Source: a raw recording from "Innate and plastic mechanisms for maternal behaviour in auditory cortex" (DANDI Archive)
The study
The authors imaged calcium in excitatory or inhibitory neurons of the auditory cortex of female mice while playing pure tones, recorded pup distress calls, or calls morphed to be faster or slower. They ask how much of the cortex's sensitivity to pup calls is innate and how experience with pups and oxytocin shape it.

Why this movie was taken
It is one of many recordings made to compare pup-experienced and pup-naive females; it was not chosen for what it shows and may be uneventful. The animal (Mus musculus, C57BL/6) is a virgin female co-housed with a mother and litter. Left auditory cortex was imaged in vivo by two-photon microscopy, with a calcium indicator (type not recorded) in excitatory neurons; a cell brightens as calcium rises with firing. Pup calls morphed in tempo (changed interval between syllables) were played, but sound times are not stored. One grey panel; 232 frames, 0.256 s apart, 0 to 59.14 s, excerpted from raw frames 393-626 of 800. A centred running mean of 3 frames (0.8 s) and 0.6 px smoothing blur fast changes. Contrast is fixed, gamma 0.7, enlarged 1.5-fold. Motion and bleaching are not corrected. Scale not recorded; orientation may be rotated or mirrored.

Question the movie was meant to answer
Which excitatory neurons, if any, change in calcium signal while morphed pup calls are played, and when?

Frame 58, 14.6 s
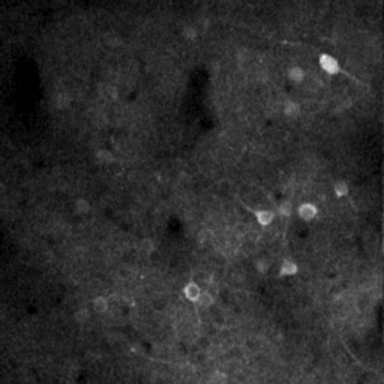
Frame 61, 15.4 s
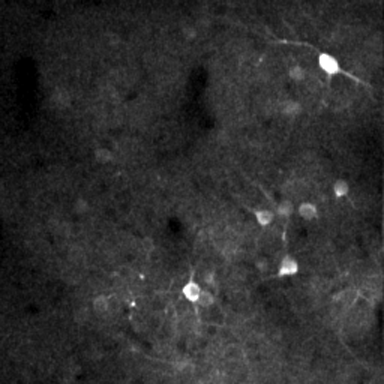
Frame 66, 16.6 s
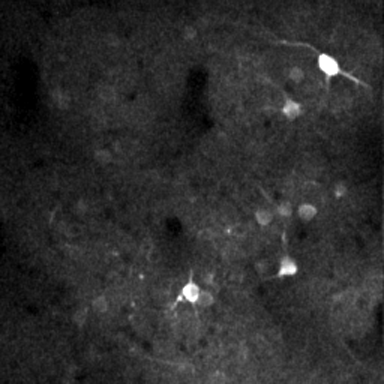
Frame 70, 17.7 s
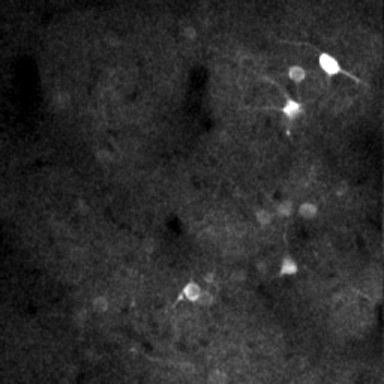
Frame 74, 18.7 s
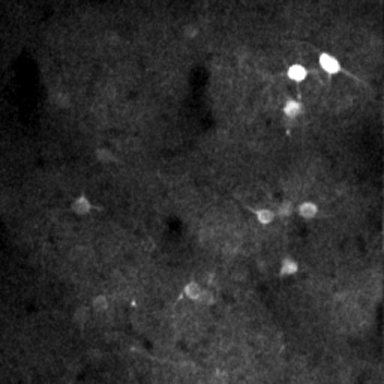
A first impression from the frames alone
A small ensemble recurs irregularly with changing membership. Seen: the flanking pair, pyramidal-shaped, ring-shaped, outlying and oval cells brighten nearly together at 14.1-14.6 s. Most of them, without the oval cell, do so again at 40.7-41.5 s. Subsets follow near 44, 48 and 57 s. The steady cell between the flanking pair does not join. The same cells also fire singly. Inference: common input reaches an overlapping set of cells on top of private drive. The input could be a pup call, an arousal-linked event or a spontaneous network event. The intervals (about 26, 3, 4 and 9 s) argue against a simple fixed rhythm, but an irregular stimulus schedule would also give them.

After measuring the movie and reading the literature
Same handful of cortical cells fires together repeatedly
In the hearing cortex of one mouse being played pup calls, six neurons brightened together, at least four of them did so again 26 seconds later, and groups of two or three repeated it after that, but sound times were not stored, so what drove them cannot be told.

What drives these cells was not testable: the recording stores no sound times, behaviour or silent period. What can be tested is whether the same cells come on together.

They do. Six of six named excitatory cells start rising at 14.3-14.6 s, and four of six start again at 40.7-41.0 s, with a fifth rising more slowly and two unnamed cells joining. Two or three of the six recur at 44, 48 and 57 s. Because the group was chosen by its coincidence, I fixed it from the first volley and tested only later frames: 13 coincident pairs against 3.3 expected, while other cells had 1 against 3.25. Without both large volleys the group still has 7 against 1.3. This held in nine of nine combinations of neuropil weight and threshold.

Several measurements weaken it. Peak coincidence over all active cells is significant at three and five frames (p=0.0026, 0.026), not seven (p=0.11), and the count of large volleys only at three. Automatic detection of 60 regions finds both volleys, but many regions are processes of the same neurons; among 14 soma-like regions only the second passes (5 of 14, p=0.0225), with four members shared against 1.8 expected. The group made no coincidences between the volleys, and each later trio alone is chance-sized.

Image offset reached 1.41 px at volley 1, but frames were registered and the steady cell between the flanking pair stayed flat. Averaging three frames blurs each cell's timing by about 0.3 s each way and widens coincidences, but the shifted traces carry the same blur, so it should not create the excess. A single optical plane without projection was used. The clip is 234 of 800 raw frames; if it was picked for activity, the p values are optimistic, and the contrast setting clips only the brightest peaks.

Two of two prototypical-call movies suggest a shared 10.24 s clock (p=0.002, 0.06; common phase, r=0.76), but none of four morphed-call movies, this one included, shows it significantly. Sound, arousal and ongoing activity remain open. Synchronous events occur in three of five other movies; the same members recurred in neither of two testable.

The nearest paper opened, PMC9534770, already describes synchronous ongoing and evoked events with imperfectly reproduced assemblies in awake mouse auditory cortex. Only the setting, one pup-experienced female, is left as new. The source paper could not be read beyond its abstract.

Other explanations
1. Chance: about 4% for recurrence of the group, since the later-only tests reject it; each trio at 44, 48 or 57 s alone is chance-sized, and volley 1 alone fails in the automated soma-only test. 2. Motion or focus: about 3%; up to 1.41 px offset at volley 1, but registered, frame-to-frame <=0.5 px, the steady cell between the flanking pair stays flat and dendrites light up. 3. Neuropil bleed: about 2%; result unchanged at weights 0 to 1. RingN's small rise may be bleed. 4. Arousal or twitch: open, no behaviour record. 5. Fixed rhythm: not supported, not excluded in 59 s.

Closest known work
Nearest: PMC9534770 (passages opened): synchronous population events in awake mouse auditory cortex, ongoing (0.42 Hz) and sound evoked, beyond independent firing, clustered into imperfectly reproduced assemblies. Same: joint events, variable membership, same area. Differs: 30 Hz, up to 1,200 cells, known sounds, no pup calls. Left as new: only the setting (one pup-experienced female hearing morphed calls). PMC6737089 (passages): variable ensembles and avalanches in A1. PMC12685297 (passages): same sound, differing ensembles. PMC8376248 (passages): core and flexible ensemble cells, visual cortex. PMC13326863 (passages): auditory cortex subsets modulated by spontaneous or sound-triggered twitches. PMC4697675 (not opened, search 22): discrete response states.

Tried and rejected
Stimulus clock at 40 frames here (p=0.95-0.97); period scan (6.6 s p=0.17; clipped 3.2 s p=0.07; halves 3.8 and 3.2 s); common phase among morphed-call movies (fold correlations -0.44 to 0.24); order of cells within volleys (half-rises within 0.5 s, finer than 0.8 s averaging resolves, and order differs); volleys among cells outside the group (maximum 2, p=1.0). A check returned no output; checks replace it. My earlier statement that drift was subpixel at both volleys was wrong for volley 1, and '4 of 5' other movies is now 3 of 5.

